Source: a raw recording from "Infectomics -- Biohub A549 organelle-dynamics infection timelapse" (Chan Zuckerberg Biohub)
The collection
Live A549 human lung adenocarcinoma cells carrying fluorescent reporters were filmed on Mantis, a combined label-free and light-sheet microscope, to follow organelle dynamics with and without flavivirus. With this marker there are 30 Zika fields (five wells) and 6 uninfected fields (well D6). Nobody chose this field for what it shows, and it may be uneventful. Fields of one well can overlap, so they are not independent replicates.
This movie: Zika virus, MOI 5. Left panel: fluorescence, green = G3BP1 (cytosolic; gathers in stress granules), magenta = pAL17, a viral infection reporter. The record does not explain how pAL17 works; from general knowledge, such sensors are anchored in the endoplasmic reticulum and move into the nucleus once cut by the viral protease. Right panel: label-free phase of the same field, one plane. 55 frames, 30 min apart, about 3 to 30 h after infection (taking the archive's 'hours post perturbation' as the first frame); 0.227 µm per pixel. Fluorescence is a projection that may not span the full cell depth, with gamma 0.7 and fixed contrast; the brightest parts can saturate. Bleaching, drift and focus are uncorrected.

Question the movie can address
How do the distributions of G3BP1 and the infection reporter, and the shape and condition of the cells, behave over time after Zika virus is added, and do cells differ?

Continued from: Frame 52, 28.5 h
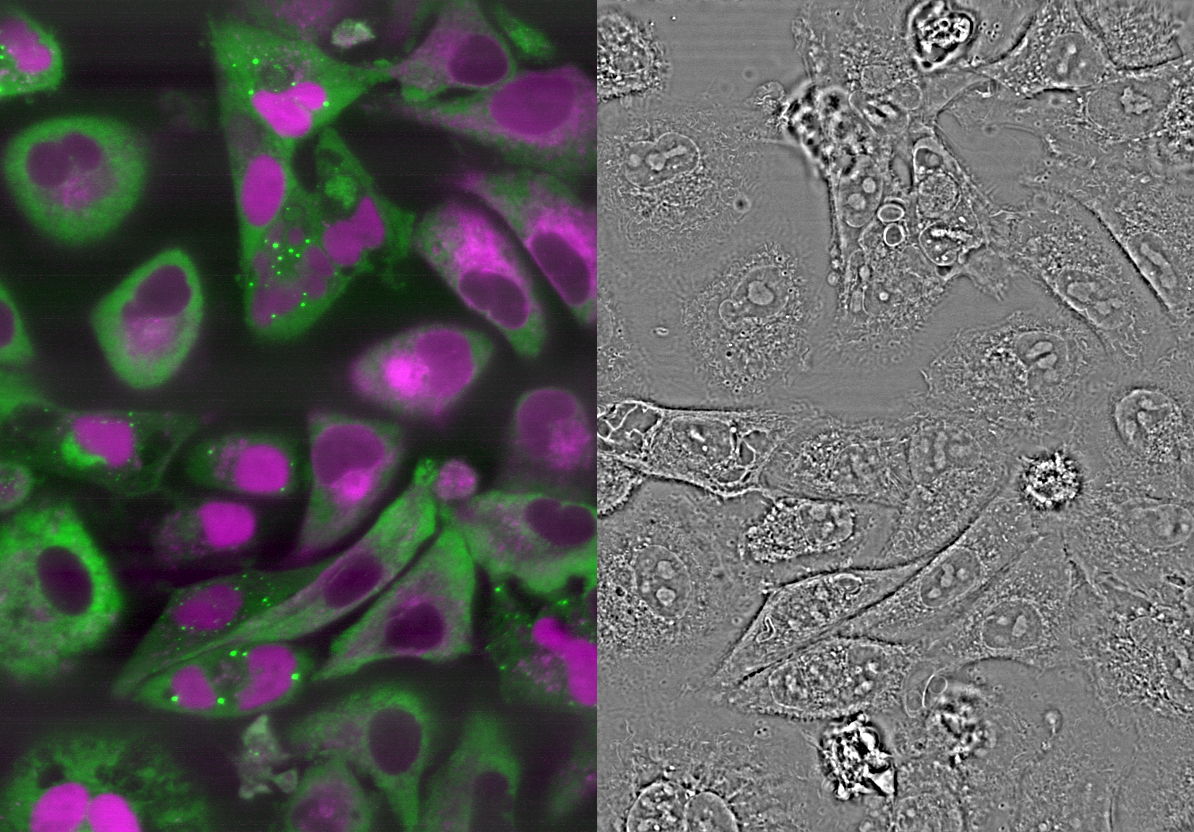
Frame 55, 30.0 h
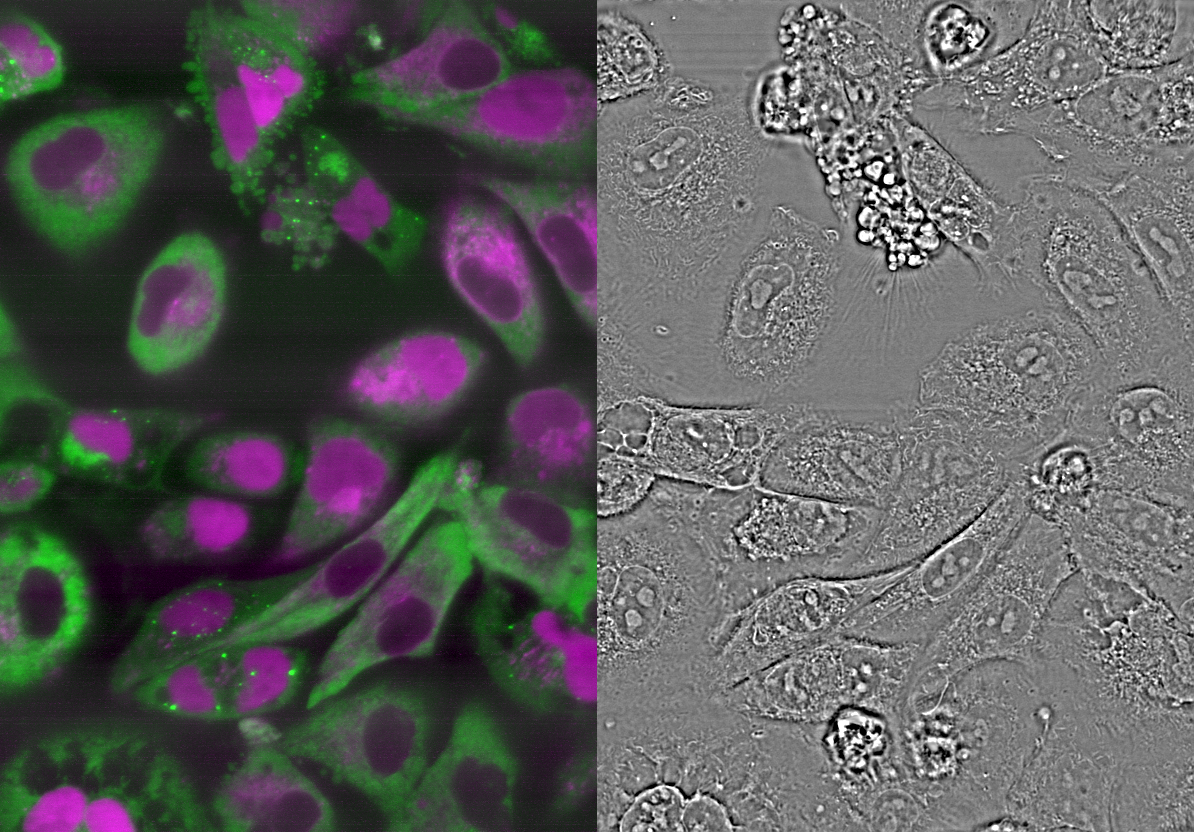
The granule-bearing cell with the lobed nucleus collapses, probably by apoptosis, about 17 h after its first granules. It is still spread at 29.0 h; by 29.5 h its margin retracts and blebs, leaving retraction fibres, and its nuclear lobes become small rounded bodies. By 30.0 h it is a cluster of blebs with most nuclear pAL17 gone and some G3BP1 granules still visible, so the condensates outlast cell shape. Its nuclear defect could have contributed as well as infection. The two cells pressed against it from above bleb around their shared edge but keep bright nuclear pAL17, while the right-hand neighbour gains small granules beside its juxtanuclear G3BP1 pool.

Two reporter-rich cells in the centre raise nuclear pAL17 stepwise from 29.0 h, strengthening the case for late cleavage, if pAL17 is a protease sensor. Others remain dark-nucleated with diffuse G3BP1. Over the movie, relocation usually preceded granules and injury, but timing and outcome varied. In two uninfected fields of this dataset nuclei stay dark, and neither granules nor blebbing collapses like these are evident, which supports a link to Zika without proving infection of any one cell here.

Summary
Zika builds its replication sites on ER membranes, and its protease would be expected to release an ER-anchored sensor, which pAL17 probably is, into the nucleus. At 3–5.5 h the A549 cells keep pAL17 mostly outside nuclei and G3BP1 diffuse, and several divide. From about 6–8.5 h, some nuclei gain smooth pAL17 signal while neighbours stay dark; others follow after 14.5 h and as late as 28–30 h. G3BP1 condenses first at 9.5 h in an upper-left edge cell, at 12.5 h in a cell with a lobed nucleus, then in other pAL17-bright cells. These probable stress granules shrink and return, suggesting a fluctuating translation block. Some cells also form a juxtanuclear G3BP1 pool or vacuolate, at times reversibly. The large upper cell collapses into blebs at 22 h, rounds up briefly, then loses most fluorescence by 25 h. Other cells collapse by 23.5, 24.5, 26 and 26.5 h, and the lobed-nucleus cell by 30 h. Dark-nucleated cells mostly remain spread, with diffuse G3BP1.

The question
The movie answers this partly. Cells clearly differ: at 14.5 and 22 h, pAL17-bright nuclei lie near dark ones in reporter-rich cells, so reporter abundance alone cannot explain relocation. G3BP1 is diffuse at 3 and 6.5 h, but granular in several, not all, pAL17-bright cells at 14.5, 22 and 30 h. Relocation usually preceded granules, vacuolation or blebbing; the exception is one dark-nucleated daughter that carried tiny granules at 23–24 h and collapsed by 26 h. Two uninfected fields keep dark nuclei to 30 h without comparable granules or collapses, while a Zika field from another well shows all three. The changes therefore go with virus exposure, but the controls come from one well, pAL17's mechanism is undocumented, and infection of single cells was not independently measured.

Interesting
1. pAL17-positive cells still enter mitosis. One disperses its nuclear reporter at 23 h, and both daughters re-concentrate it by 25 h, while daughters of dark-nucleated cells stay dark for hours. This suggests inheritance of a soluble, importable fragment; I am fairly confident of the behaviour, less of cleavage. An uncleavable sensor, or a protease inhibitor added before division, would test it. Another such division apparently ended binucleate at 14.5 h; a membrane marker could confirm failed cytokinesis.

2. G3BP1 forms a juxtanuclear pool that fades, returns and coexists with granules (left-hand cell, 15.5–30 h); in the large upper cell it breaks into fine puncta at 20 h as granules appear. Zika replication vesicles can gather on one side of the nucleus in A549 cells (PMC13288479) and G3BP1 can overlap viral double-stranded RNA (PMC6613768), but displaced cytosol is possible; confidence is moderate for the pool, low for its cause. Staining for double-stranded RNA, NS3 and eIF3, plus cycloheximide, would separate replication sites from stress granules.

3. Large cavities reverse: the binucleate cell swells from 19 h and refills by 22 h. This suggests recoverable ER or endosomal swelling rather than committed death. I am fairly confident of the reversal, not of the cavities' origin; live ER and endosome markers would identify it.

